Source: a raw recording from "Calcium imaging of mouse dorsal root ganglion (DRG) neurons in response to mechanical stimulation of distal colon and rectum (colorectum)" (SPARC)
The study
The authors image whole DRGs, ex vivo and still connected to the colorectum, to characterise how colorectal sensory neurons respond to mechanical and chemical stimuli and where they lie in thoracolumbar and lumbosacral ganglia.

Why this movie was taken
It is one of many recordings across ganglia, mice and stimuli, not chosen for its content, and may be uneventful. It shows the L6 DRG of a male mouse (20.8 weeks, zymosan group). VGLUT2 neurons express GCaMP6f (brighter when calcium rises); widefield. The file name indicates mucosal shear (fluid flow along the colorectal lining); onset times are not recorded. Only a small share of the neurons serve the colon. Top: fluorescence, reduced in size. Bottom: the same field, aligned, showing each spot's rise over baseline relative to its surroundings (black none, white 4%), lightly smoothed; it hides field-wide changes, and focus shifts, movement or debris can light it up. Rings or crescents there during shifts are probably dust. 175 frames, about 35 s (estimated), one frame in 12 kept, so brief events can be missed. Scale unknown.

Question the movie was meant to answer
Do any neurons in this ganglion change their calcium signal during mucosal shear, and if so which, when and for how long?

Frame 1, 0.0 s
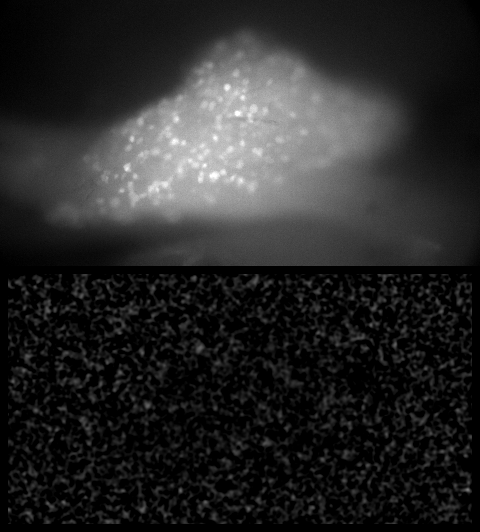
The L6 ganglion houses the cell bodies of sensory neurons that link pelvic and hindlimb tissues to the spinal cord. Each has one axon that splits, with one branch to the periphery and one to the cord. Here the peripheral path to the colorectum is intact, so fluid shear along the mucosa can open mechanically gated channels in the endings, or act through signals from the epithelium. If spikes result and invade the soma, voltage-gated calcium channels open and GCaMP6f brightens within a fraction of a second, then usually returns to baseline within 1–2 s of a spike in these somata [PMC6513768]. VGLUT2 marks glutamatergic neurons, which are most DRG neurons; only about 3% of labelled lumbosacral cells were traced to the colorectum in other work [PMC6513768], so the label does not pick out colon afferents. Zymosan is used in mice to produce colorectal hypersensitivity, though one recording cannot test that.

At the start the ganglion appears quiet. Scores of round somata stand out, crowded toward one flank, over a haze of out-of-focus cells and axons. Their differing brightness probably reflects indicator expression, depth and resting calcium, and is not evidence of firing. The relative-change map holds mostly fine speckle across tissue and background alike, with a few slightly brighter specks that one noisy frame cannot class as active neurons.

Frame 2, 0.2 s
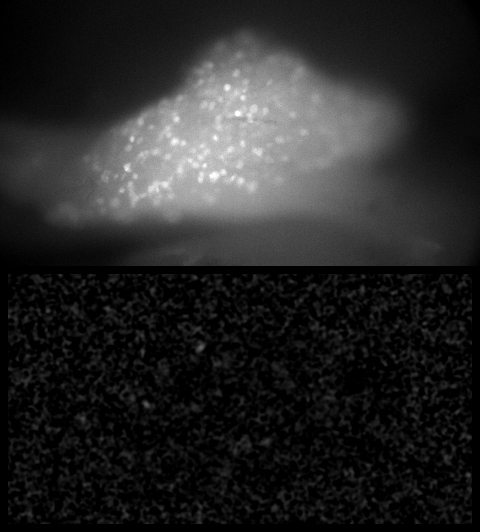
Nearly all neurons in the ganglion stay quiet, with no sign of a coordinated response to shear. Three small spots persist where faint specks lay at the start: one near the ganglion's margin on the cell-rich flank, one deeper among the somata, and a weaker one at the far edge of the crowded region. They stand out better now, partly because the surrounding speckle has dimmed.

The two clearer ones are roughly soma-sized and only 1–1.5% above their surroundings, with no brightening obvious by eye in the fluorescence. One possibility is that these neurons hold slightly raised calcium from sparse ongoing firing or from activity before the recording began; a slow baseline drift or a small focus shift over a bright cell could look the same. Because all were already present at the first frame and stimulus onset is unknown, they cannot be tied to shear. A fade over the next second or two would favour calcium.

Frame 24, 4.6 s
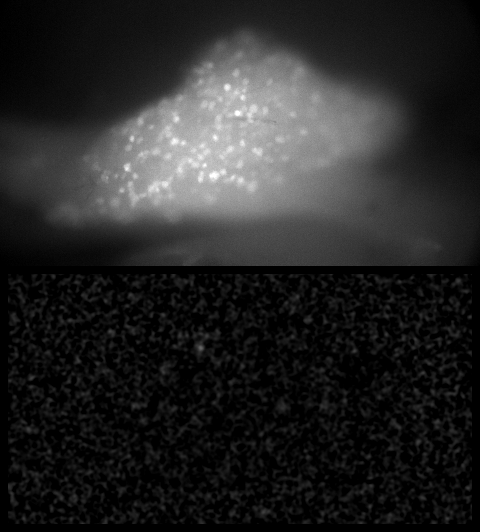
No neuron newly joins in over these four seconds, so the ganglion still shows no recruitment by shear, and the weak candidates now part ways. The deeper one fades gradually, to about half by 2.2–2.4 s and into the speckle by about 3 s. The third, at the far edge of the crowded region, declines more slowly still. These fades are slower than the 1–2 s over which GCaMP6f usually recovers after a spike, so firing that tails off fits better than clearance after one brief burst, though slow baseline drift could do the same.

The candidate near the margin stays in place, steady to about 2.4 s, then dims by about a quarter and holds to 4.6 s. This outlasts the indicator's usual recovery, so if it is a neuron, it is probably still firing sparsely or clearing calcium slowly. Slow drift in focus or bleaching relative to its baseline could look similar, and no soma there visibly brightens by eye in the fluorescence. Having been raised from the first frame, it looks more like background activity than a response starting here.

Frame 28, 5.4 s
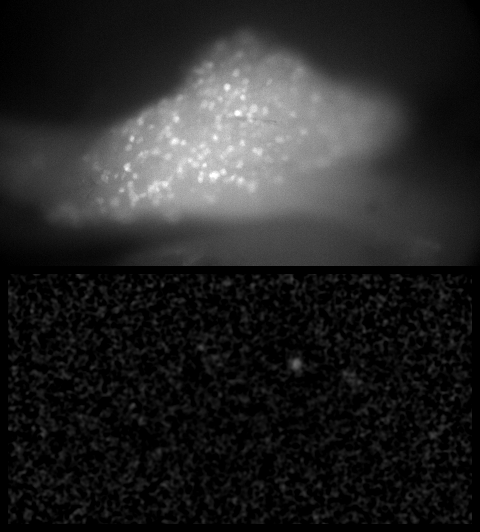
One neuron has probably begun firing in the sparser, blurrier part of the ganglion, away from the crowded flank. A compact, roughly soma-sized signal emerges there at 5.0 s, strengthens at 5.2 s and is brightest at 5.4 s, about 2% above its surroundings. A climb over several tenths of a second suggests calcium building through a short train of spikes, since a single spike would usually peak sooner. No sharp soma is visible there in the fluorescence, so the cell probably lies below focus, with overlying haze diluting its rise. A focus shift is less likely because bright somata elsewhere do not light up with it, though drifting debris is not excluded.

A fainter, more diffuse patch beside it, farther from the crowded flank, appears only at 5.4 s and may be a second, deeper neuron. The marginal candidate has nearly faded. The new signal has a clear onset, so it could be a shear response, but spontaneous firing would look the same.

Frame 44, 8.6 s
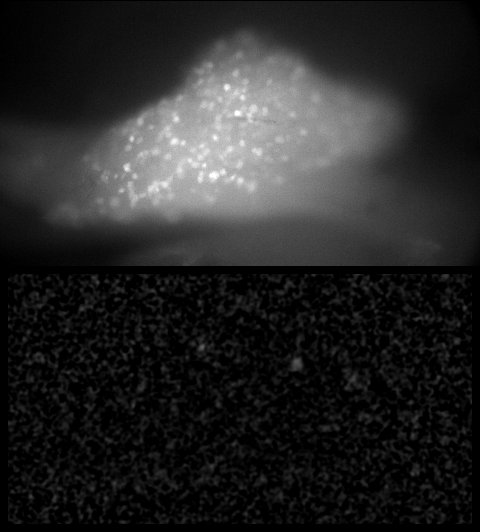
The neuron that lit up at about 5 s has probably kept firing: its signal holds near peak through about 7.0 s, then eases by about a third and is still clear at 8.6 s. GCaMP6f would usually recover well within this time after a brief burst, so calcium entry seems to be continuing, likely from repeated spikes, rather than the short train suggested earlier. Its fixed position also argues against drifting debris.

The diffuse patch beside it persists in place, strengthening the case for a second, deeper neuron, although its blur could equally cover several cells or axons. The marginal candidate recovers from its dip and by about 7.4 s is back near its starting level of 1.5%. This overlap could reflect shared drive from shear, but a small lasting tissue or focus shift could also hold these signals up. A fourth signal appears near the dark fibre from about 6.0 to 8.2 s. It is a tiny spot, about half a soma wide, on the edge of a sharply focused soma. The fluorescence there rises by about 3% while the fibre and the rest of that soma do not change. A small calcium source, such as a cell or process tucked against that soma, would fit, but its size leaves a whole neuron unproven. Most neurons remain quiet.

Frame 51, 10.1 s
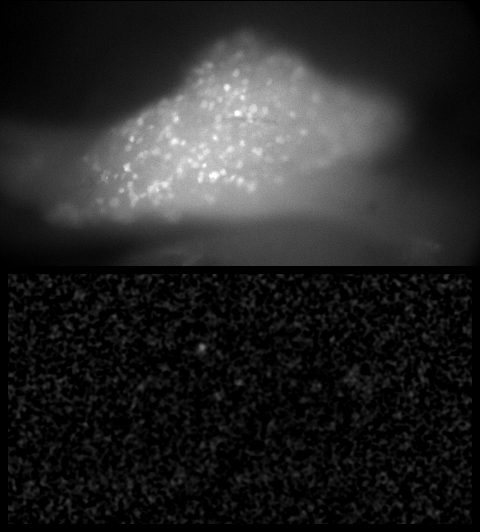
The neuron in the sparser region has apparently stopped firing, or slowed too far for its signal to be detected. It is still visible at 9.1 s, falls to half its peak by about 9.5 s and is lost in the speckle by about 10.1 s. A fall over about a second fits GCaMP6f reporting calcium clearance once spikes cease, closing an episode of just over four seconds. This weakens the idea that a lasting focus or tissue shift held the signal up, though a shift that reversed could still explain it.

The marginal candidate does not follow it down. It holds at about 1.5% above its surroundings, the level it regained near 7.4 s, with at most a slight rise at 10.1 s that is no larger than its earlier fluctuations. If it is a neuron, its sparse firing has probably just continued. One cell quieting while the other holds steady argues against one shared drive governing both, although shear could engage endings at different times. The diffuse patch outlasts its compact neighbour, so it is not simply scattered light from that cell; slow blur in deep tissue remains possible. Most of the ganglion stays quiet.

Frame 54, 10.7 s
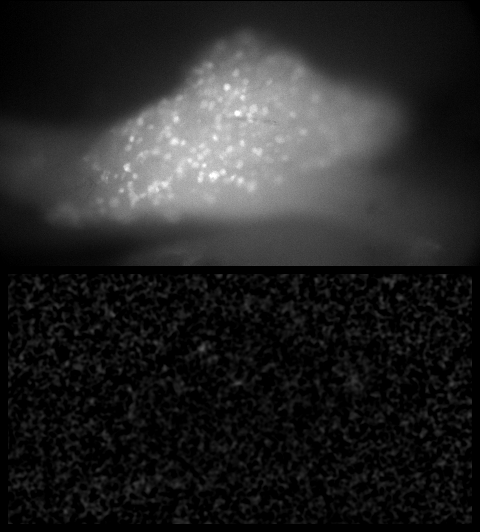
The neuron near the margin, if that is what this signal is, eases slightly but does not fall silent. Its spot holds through 10.3 s, then by 10.5 s drops by about a quarter and stays there at 10.7 s, still in place. A small decline over a few tenths of a second could be GCaMP6f following a slight slowing of sparse firing, but it is close to the spot's ordinary fluctuation. Together with its steady level over the previous three seconds, this looks more like weak ongoing activity than a burst or a sustained shear response, although a brief response is not excluded.

The diffuse patch in the sparser region persists, little changed and still detectable. The compact neuron beside it stays silent, and no other neuron is recruited.

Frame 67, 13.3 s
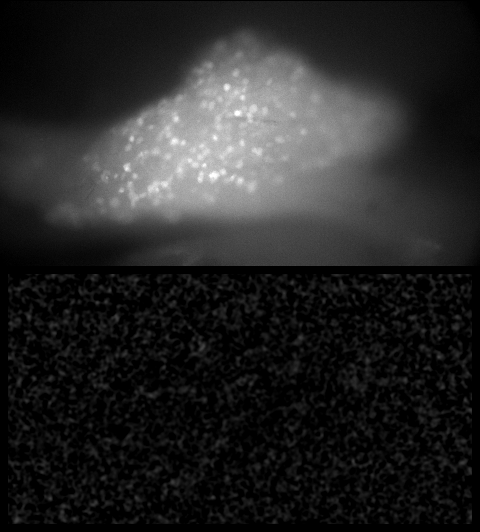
The ganglion remains close to baseline, and no further neuron is recruited over these 2.6 s. The marginal candidate hovers about 1% above its surroundings through 12.5 s, then is barely distinguishable from the speckle at 12.9 and 13.3 s. Its small ups and downs are no larger than the noise, so they cannot be read as separate bursts. A decline this gradual makes unfinished calcium clearance alone less likely. Sparse firing that is tailing off is probably holding the soma's calcium slightly up, although a slow baseline or focus offset would look the same.

The diffuse patch in the sparser region also persists at the edge of detection. It rose together with its compact neighbour but, unlike that cell, has faded only slightly. Such a slow tail fits several blurred cells or axons, or a slow optical change, as well as one deep neuron. The compact neighbour does not clearly resume firing, so its episode from about 5 to 9 s remains the best candidate response, with no repeat so far to link it to shear.

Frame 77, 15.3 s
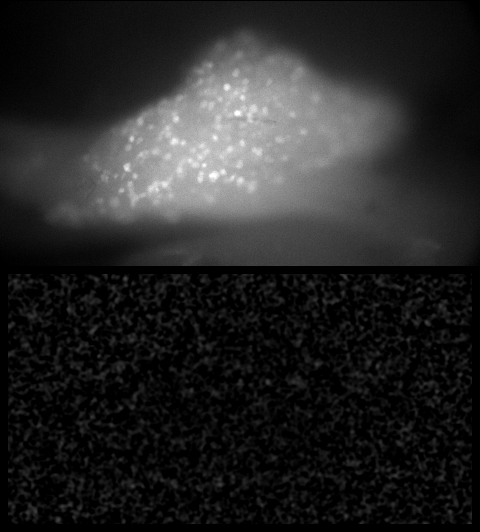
The ganglion drifts back toward baseline, and no new neuron is convincingly recruited. In the sparser region, the diffuse patch briefly strengthens at 13.7 s and gains a more compact core at 13.9 s, about 1% above its surroundings. It then spreads back into the speckle by 14.3–14.5 s. A rise and fall within about a second suits GCaMP6f following a few spikes in a deep neuron, so the patch is slightly better evidence for one than the last note allowed. At this size, though, it is barely above noise.

The marginal candidate continues its slow decline and merges with the speckle at about 14.5–15.3 s. The tiny source beside the dark fibre switches on again as these two fade, brightening from 14.3 s, peaking at 14.9–15.1 s and easing by 15.3 s. The tissue is still and its sharpness steady over this second, so a movement or focus change is not a good explanation; a second brief calcium rise in a small source is more likely. The compact neuron stays silent, and nothing here links activity to shear.

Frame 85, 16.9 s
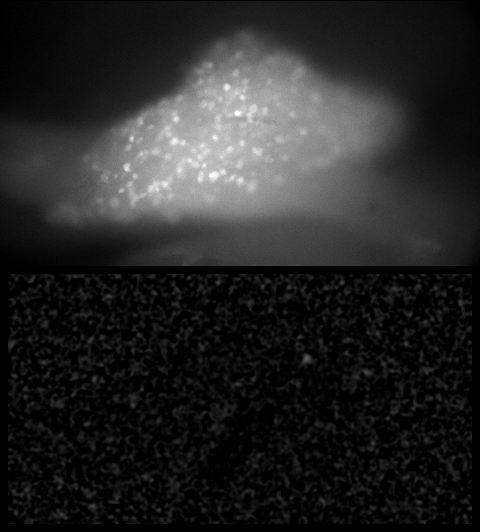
A different neuron in the sparser region has probably started firing. It lies close beside the cell active from about 5 to 9 s, a little more than one soma width away and on the side away from the crowded flank, and its spot is rounder and smaller, so it is probably nearer focus. It is at most a faint trace through 16.1 s, rises by 16.3 s, and at 16.7 and 16.9 s is compact and 1–1.5% above its surroundings. This build-up over about half a second suggests calcium accumulating through several spikes. The earlier neuron stays silent at its own position, so the two neighbours are not firing together. A second cell joining about seven seconds after the first stopped could mean a later mechanical drive or independent spontaneous firing.

A very faint patch lies farther out again, too weak to show that a deeper cell has joined. A broad dim band crosses the crowded flank in the map and may be a passing shadow, but the tissue does not shift as this neuron brightens. The marginal candidate stays undetected, and the ganglion otherwise remains quiet.

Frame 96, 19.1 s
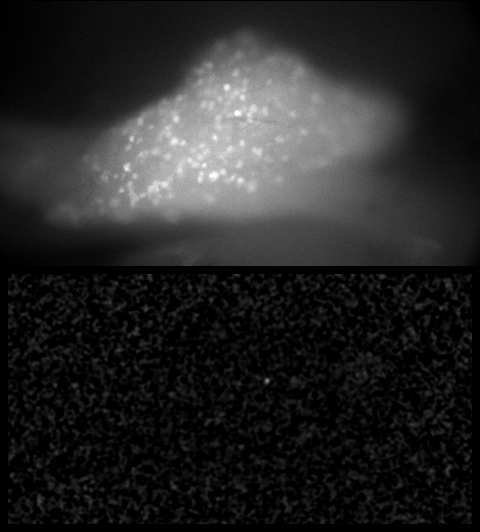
The second neuron in the sparser region has probably stopped firing after one short episode. Its signal weakens by 17.3 s, is below half its peak by 18.1 s and is gone by about 18.7 s. A loss over roughly a second fits GCaMP6f following calcium clearance after a few spikes. The bout lasts about 2 s, against more than four for its neighbour earlier, so the two cells differ in both timing and duration, with nothing tying either bout to shear.

The tiny source beside the dark fibre becomes active again, rising through 17.7 s, peaking near 18.7 s at about 4% in the fluorescence and easing at 19.1 s. It is still only about half a soma wide. The fibre keeps the same contrast and the tissue does not move, so a focus change is unlikely, and this looks like another calcium episode in a small cell or process. It climbs while the neuron fades, so these two do not share one drive. A very faint haze farther out is too broad to assign to one cell, and no other neuron is recruited.

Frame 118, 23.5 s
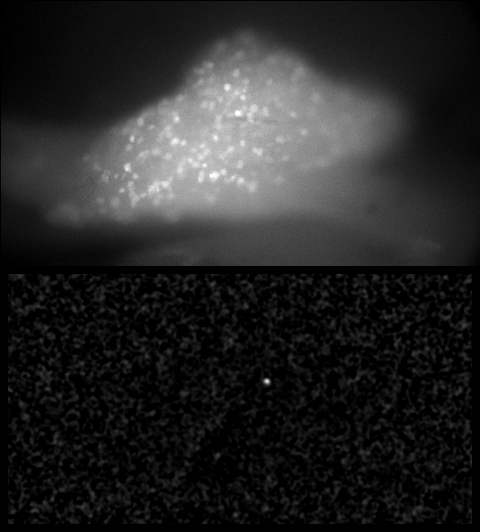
The tiny source beside the dark fibre enters its longest active period, while no other neuron is convincingly recruited over these four seconds. Its signal returns almost to baseline at 19.9–20.1 s, jumps within about 0.6 s, then climbs in steps to about 3% above its surroundings by 23.5 s, the strongest signal so far; in the fluorescence itself the spot brightens by about 6%. A quick onset followed by a slow climb is how calcium would sum in a cell that keeps firing.

The spot grows brighter but not wider, so it is still only about half the width of a typical soma, and a whole cell body cannot be assumed. It sits on the edge of a sharply focused soma whose other side does not brighten, and nothing beside it darkens, so that soma has not simply moved. The fibre does not change in contrast either, which argues against the fibre uncovering light. Any tissue movement at 23.5 s is under a tenth of a soma width and comes after most of the rise. A calcium rise is therefore more likely than an optical one, though a moving bright particle is not excluded and nothing ties it to shear. Both neurons in the sparser region and the marginal candidate stay silent.

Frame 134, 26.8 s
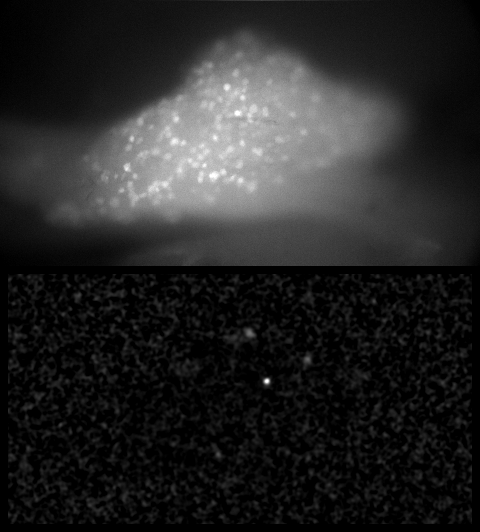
Several neurons may now be active at once, the closest this ganglion has come to a shared response. Near its apex, a soma-sized patch appears at about 25.5 s and grows to about 1.5% above its surroundings by 26.8 s. This is slower than GCaMP6f's response to one spike, so calcium may be building through sparse repeated firing in a defocused cell. From about 26.2 s a second spot rises in the blurrier tissue to nearly the same level by 26.8 s. It lies where the second sparse-region neuron fired at 16–18 s, so this is probably that cell starting a second bout. A weaker spot on the crowded flank, barely above noise from about 24.5 s, also persists.

The tiny source beside the dark fibre strengthens by about a fifth over the same seconds, so it is not simply a fixed optical offset. The clustered timing could reflect shear recruiting several afferents. Small tissue jitter, a fraction of a soma width, is present, but most bright somata do not light up, which weakens movement or focus as the cause without excluding it.

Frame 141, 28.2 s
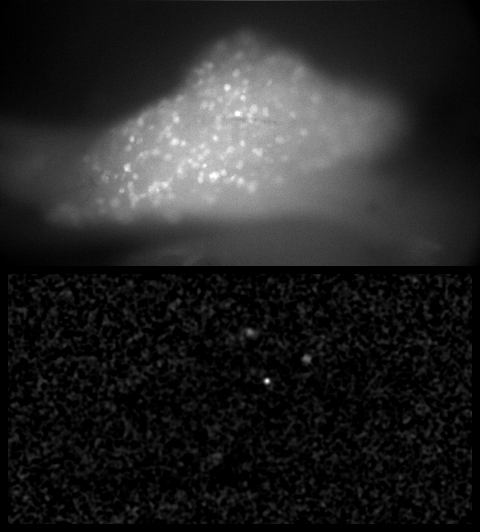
The apex candidate and the neuron in the blurrier tissue are now clearly active together. The neuron in the blurrier tissue climbs smoothly to nearly 2% above its surroundings at 27.6–27.8 s, and the apex candidate reaches about 2% at 27.4–27.6 s. Both then ease to about 1.6% by 28.2 s. A rise over about a second suggests calcium accumulating from repeated spikes, and the joint easing suggests that firing in both cells has begun to slow. The apex candidate started nearly a second earlier, but their peaks fall within a few tenths of a second.

This close match is what shared shear input to two afferents could produce. It is also what one common movement or focus change would produce, so timing alone cannot exclude an optical cause. Against that, only these two places brighten while the sharply focused somata around them do not. Independent spontaneous firing that happens to overlap fits as well. The source beside the dark fibre stays strong, dipping by about a tenth, and nearly all other neurons stay quiet.

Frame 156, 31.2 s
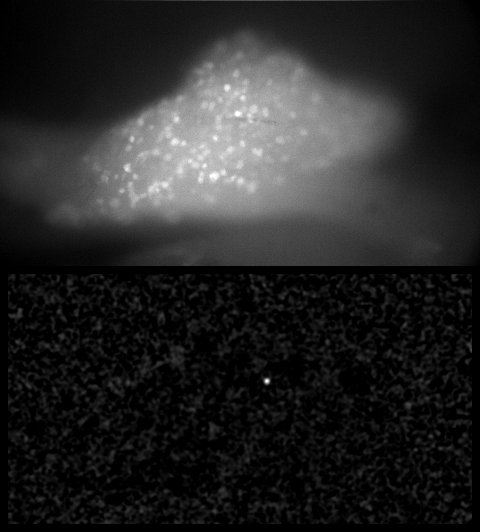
The overlapping activity in the ganglion has ended, with both soft-edged candidates falling quiet. The neuron in the blurrier tissue drops below half by 29.0 s, leaving only a weak remainder until about 30.8 s, while the apex candidate weakens from 29.2 s and is near noise by 29.8 s. Losses this quick fit GCaMP6f following calcium clearance once firing slows or stops. The apex episode therefore lasted about 4 s and its partner's main bout about 2.5 s, with staggered starts, nearly shared peaks and endings about half a second apart. A shared shear input being withdrawn could produce this, but so could a small focus change reversing, and without a stimulus time neither can be chosen.

The source beside the dark fibre does not fade with them, so it does not share their drive. It dips slightly near 28.4 s, recovers as they fade and is still near its maximum at 31.2 s. Sustained firing in a small cell or process could hold it there, since the fibre and the neighbouring somata have not changed with it. On the crowded flank a small spot just above noise appears at about 30.2–31.0 s, and a broader faint haze nearer the margin cannot be assigned to one neuron.

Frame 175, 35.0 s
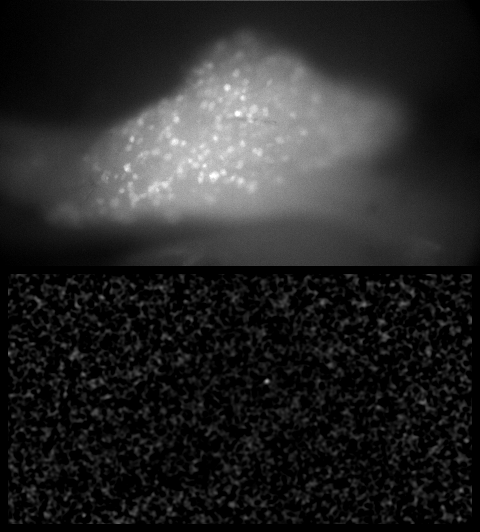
One neuron on the crowded flank may be weakly active as the recording ends. A small spot among the somata, where a faint one showed briefly at about 30.5 s, is clear from 32.2 s, reaches a little over 1% above its surroundings at 33.4–33.6 s and eases only slightly by 34.8 s. In the last frame it is lost to stronger speckle, so its end is not captured. A rise lasting two seconds or more fits GCaMP6f following sparse repeated spikes, but slow drift could also raise a signal this weak.

The source beside the dark fibre finally changes, dimming gradually from 33.4–33.8 s to perhaps two-thirds of its plateau. Slowing of its firing while calcium is cleared could do this, and such a decline fits a fixed optical offset poorly.

Across the movie, a few candidate neurons brighten weakly for two to several seconds at scattered times, while nearly all others stay quiet. This is compatible with sparse shear afferents or spontaneous firing; without a stimulus time, no response to shear can be assigned.

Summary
Sensory neurons in the L6 ganglion send one axon branch to peripheral tissues and another to the spinal cord. If shear excites a colorectal ending and spikes invade the soma, calcium enters and GCaMP6f brightens. Most neurons here stayed quiet. A candidate near the margin was weakly raised from the start, dipped near 5.6 s, held to about 10 s and faded slowly into noise by about 15 s; two weaker ones faded over the first seconds. In the sparser, blurrier region one neuron probably fired from 5.0 to about 9.5 s. A second neuron, a little over one soma width away, fired from about 16.2 to 18 s and again from about 26.2 to 29 s. A diffuse patch beside them rose at about 5.4 s and faded very slowly. An apex candidate was active from about 25.5 to 29.6 s, and a weak one on the crowded flank was raised at about 30.5 s and from 32.2 s to the end. The strongest signal, half a soma wide beside the dark fibre, came in bouts at 6–8, 14.5–15.5 and 17.5–19.7 s, then stayed on from 20.3 s, reached about 3.5% and dimmed from about 33.5 s. It is more likely calcium than optical, but may not be a whole soma.

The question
The movie answers this partly. A few cells change their signal, but none can be assigned to shear from this recording alone. The best candidate is the second neuron of the sparser region, active at 16.2–18 s and 26.2–29 s. In another shear recording of this ganglion, at a different focus, a spot at the same position rose to nearly 4% from about 0.6 to 7.6 s, and it also rose in a distension recording at about 6–11 s, although tissue moved more there. The first neuron (5.0–9.5 s) had a weaker match in that distension recording and none in the other shear recording. The apex candidate and the source by the fibre had no match in the other shear recording. Most signals are only 1–2%, and without stimulus times spontaneous firing fits too. Brief events may also fall between kept frames.

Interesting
1. The second neuron of the sparser region was active at one position in this movie, another shear recording and a distension recording. It could be a colorectal afferent sensitive to both flow and stretch, a muscular-mucosal class found in L6 [PMC6513768], or a spontaneously active cell. Confidence that it is a real, recurrently active neuron: high; that shear drives it: low to moderate. Test: record without flow, then with timed, repeated shear and distension, in zymosan and control mice.

2. The apex candidate and that neuron peaked within about 0.3 s of each other near 27.6 s and faded about half a second apart. They could share afferent input, or interact within the ganglion: in mice, colonic inflammation increases gap-junction coupling among satellite glia and raises neuronal excitability [PMC4602093]. Confidence: low, since they did not fire together at 16–18 s and an optical cause is not excluded. Test: repeat trials with focus tracking, then block gap junctions.

3. The source beside the dark fibre brightened by 6–8% in the fluorescence without changing width, while the fibre and the rest of the adjoining soma stayed constant. It could be a small cell or an axon process against that soma, or a bright particle. Confidence that it is calcium: moderate. Test: image it at higher magnification and stimulate the nerve electrically.

